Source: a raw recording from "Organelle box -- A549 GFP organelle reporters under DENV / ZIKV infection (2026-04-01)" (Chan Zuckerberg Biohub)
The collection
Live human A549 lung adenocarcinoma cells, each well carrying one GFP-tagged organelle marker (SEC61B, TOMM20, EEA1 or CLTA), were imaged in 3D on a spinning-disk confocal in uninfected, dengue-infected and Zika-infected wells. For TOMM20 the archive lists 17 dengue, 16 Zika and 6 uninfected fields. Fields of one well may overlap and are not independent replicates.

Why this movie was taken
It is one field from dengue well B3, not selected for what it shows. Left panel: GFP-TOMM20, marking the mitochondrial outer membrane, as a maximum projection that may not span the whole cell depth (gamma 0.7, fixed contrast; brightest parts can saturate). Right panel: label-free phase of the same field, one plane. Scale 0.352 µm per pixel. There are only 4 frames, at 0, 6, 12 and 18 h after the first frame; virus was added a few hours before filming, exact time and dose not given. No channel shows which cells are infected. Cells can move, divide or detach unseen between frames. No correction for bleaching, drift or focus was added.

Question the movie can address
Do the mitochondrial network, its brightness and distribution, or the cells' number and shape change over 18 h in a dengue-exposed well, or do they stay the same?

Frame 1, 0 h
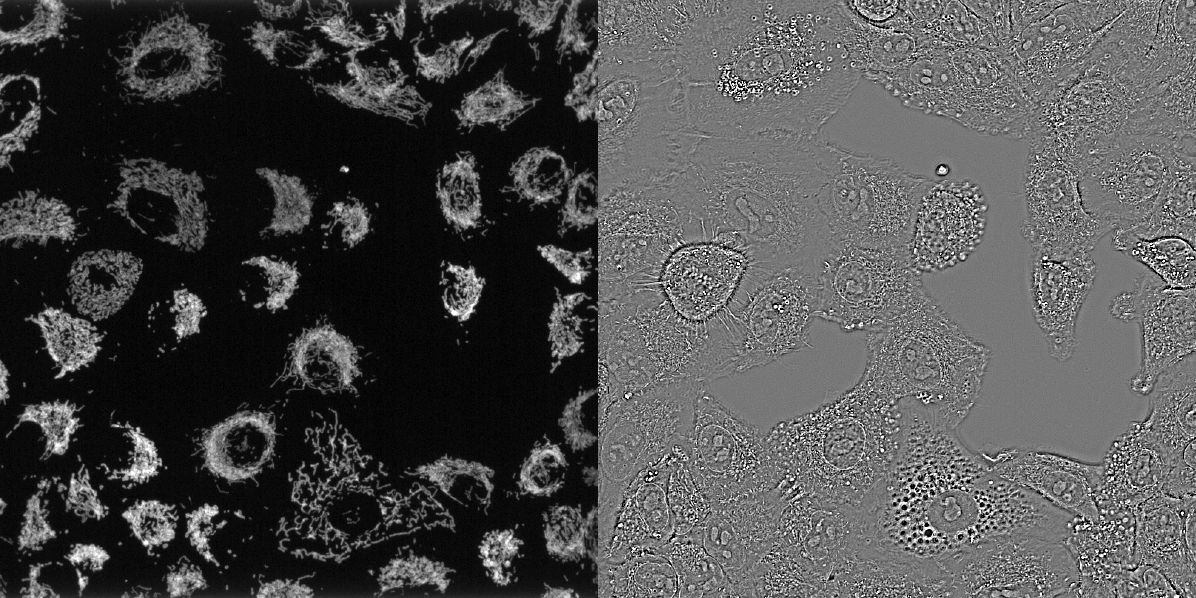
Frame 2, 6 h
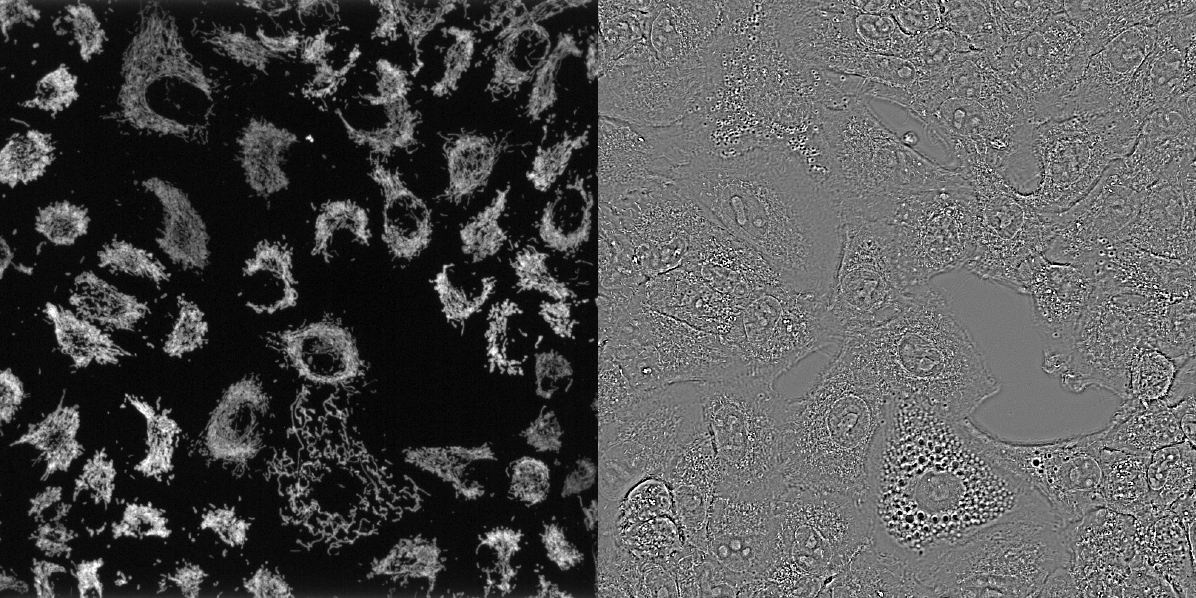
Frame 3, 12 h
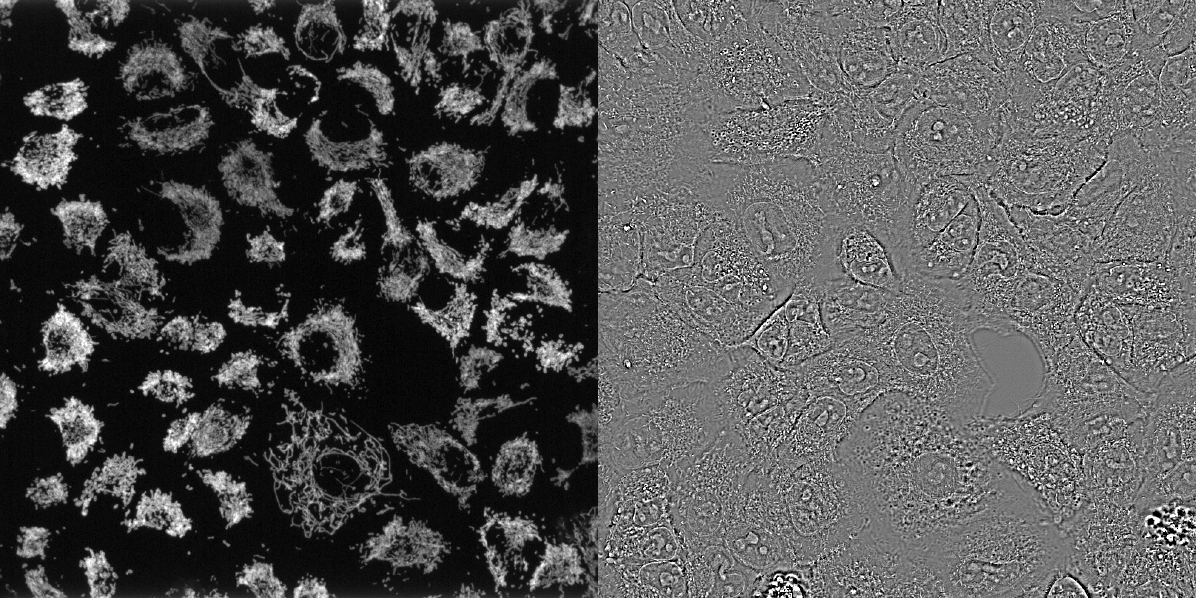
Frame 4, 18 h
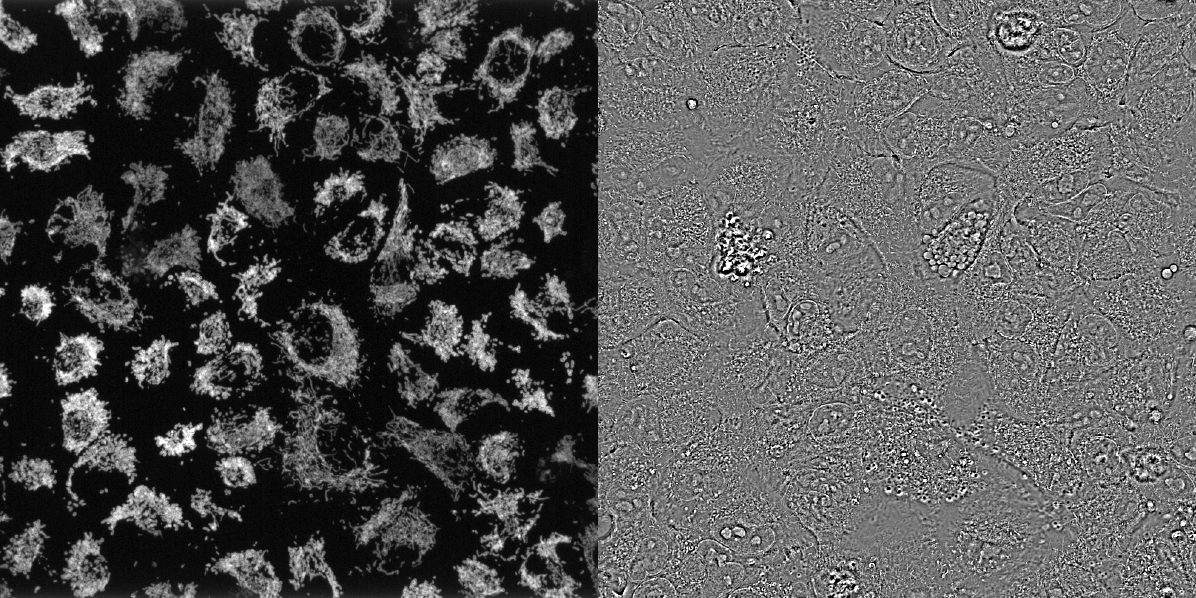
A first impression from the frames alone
A vesicle-packed cell loses its large vesicles while its mitochondrial network is rebuilt in stages. Seen: phase shows tightly packed large vesicles at 0 and 6 h and mostly smaller ones from 12 h. Its TOMM20 tubules wind between the vesicles at first, encircle the nucleus as long smooth threads at 12 h, and form a finer, denser, dimmer mesh by 18 h. No other cell in the field has such sparse, well-separated tubules. Known: dengue can induce lipophagy, and elongated mitochondria are linked to fatty-acid use in other systems. Inference: either clearance frees space and the network collapses passively, or elongation accompanies consumption of stored lipid. If the vesicles are endolysosomal vacuoles, the lipid reading fails.

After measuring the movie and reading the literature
A bubble-packed cell loses its large bubbles
In a dengue-exposed dish, one very large lung-cancer cell packed with big bubble-like vesicles no longer shows the biggest ones by 18 hours, and its mitochondria look denser and more compact, but nothing shows that the virus, fat burning or the bubble loss itself caused it.

What the case needs and lacks comes first. An infection marker, a lipid or lysosome dye, z-stacks and finer time steps cannot be had here; two runnable tests came out against parts of the claim: mitochondria are firmly excluded from vesicle centres only at 0 h, and straightening at 12 h is not supported.

What is seen, in 1 of 1 cell, is this. At 0 and 6 h one very large A549 cell is packed with vesicles about 1.5 to 2 µm across, with sparse, separate mitochondrial tubules. At 0 h TOMM20 at vesicle centres is 27 grey levels against 47±4 at shifted positions, with a ring of signal about 1.5 µm out. The largest vesicles then go: 9, 16, 1, 0 at 0, 6, 12 and 18 h, or 9, 14, 4, 0 with the threshold scaled to the cell's own contrast, whatever the ROI margin. Smaller vesicles do not all go: faint medium ones stay above background at 18 h, and small ones dip at 12 h and return.

By 18 h the network is denser within a smaller outline (coverage 0.45 to 0.60; about 1700 to 1040 µm²). It is not clearly dimmer per mitochondrial pixel.

Could the imaging have made it? TOMM20 is a projection that may omit depth, so overlap could fake density; phase is one plane, and lipid droplets change look with focus. In-cell contrast dips at 12 h while the ring around the cell is steady, so the 12 h frame overstates clearance. At 18 h contrast is highest and large vesicles are still missing, which contrast alone does not explain; a plane shift within the cell is not excluded. Only four raw frames exist and none is averaged.

Controls: 0 of 5 movies show the full sequence. One spread cell in the uninfected movie with GFP has sparse, thread-like mitochondria, so that trait is not infection-specific. One cell in a Zika well loses most vesicles by 6 h, with some back at 18 h. No cell in 2 uninfected movies is as packed with large vesicles, so an infection link is untested, not refuted.

Inferred: vesicle turnover and retraction, without need of virus, let the network compact. The open network at 12 h speaks against an immediate mechanical link. The nearest opened paper is PMC3185800, on dengue lipophagy; PMC4696832 reports impaired fusion in dengue-infected A549, and PMC5085087 vesicle-filled A549 without virus. What is left as new is a one-cell description, of modest interest.

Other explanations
1. Plane or contrast change in phase, about 20% as main cause of the apparent clearance. For: single plane; blobs turn from dark to bright by region at 6 h; in-cell contrast dips and small blobs return; PMC12914761 reports that lipid droplets look different with focus. Against: contrast-scaled counts still fall 14 to 4 to 0; at 18 h contrast is highest yet large blobs are absent; ring around the cell keeps its contrast. A plane shift inside the cell remains possible.
2. A different or overlapping cell at 18 h, or unseen division, about 12%. For: outline a third smaller, TOMM20 down 23% in 6 h, nucleus unclear in phase. Against: same neighbours and place. Does not explain the 6 to 12 h change.
3. Dengue-driven lipophagy with mitochondrial elongation, about 8%. For: reviewed in PMC3185800; no equally packed uninfected cell seen. Against: elongation not established; a Zika-well cell loses vesicles without network rebuilding; PMC4696832 reports impaired fusion in dengue-infected A549.
4. Endolysosomal vacuoles or lamellar bodies emptied or secreted: concerns vesicle identity and is compatible with the main account; not testable here. Remaining probability unassigned.

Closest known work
Nearest: PMC3185800 (passages opened), dengue lipophagy lowers lipid-droplet volume; population-level, with markers. Left as new: only the description of one unmarked cell in which large vesicles go and the mitochondrial network compacts.
PMC11051834 (passages opened): review of droplets in flavivirus infection; mechanisms of loss or accumulation unsettled.
PMC4696832 (passages opened): dengue impairs mitochondrial fusion in A549, opposite in direction to elongation.
PMC5085087 (passages opened): A549 in 25-day Ham's F12 contain uniform vesicles and multilamellar bodies without virus; no mitochondrial imaging in the passages read.
PMC13116223 (passages opened): static culture changes A549 lipid metabolism and respiration.
PMC12914761 (passages opened): appearance of lipid droplets depends on focal position.
PMC7920353 (search abstract only): influenza promotes mitochondrial elongation.

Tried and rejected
Straightness shows no straightening at 12 h. Brightness tests show no clear dimming of this cell, whereas one neighbour's mean TOMM20 fell from 0.314 to 0.228, so dimming is not special to this cell. TOMM20 exclusion at dark blobs fails the random-point test at 6, 12 and 18 h. Same test in other cells: present in the ZIKV1_5 cell at 0 h (32 vs 46±6) and 18 h (41 vs 64±9), absent in the uninfected cell, where few blobs exist. Whether bright blobs are inverted vesicles was inconclusive. Uninfected2_5 has no GFP, so served for phase only. The blob maximum of the main movie at 12 h is a rounded cell at the lower right edge, not this one. ROIs are hand-drawn and the 18 h network is too crowded for reliable lengths.

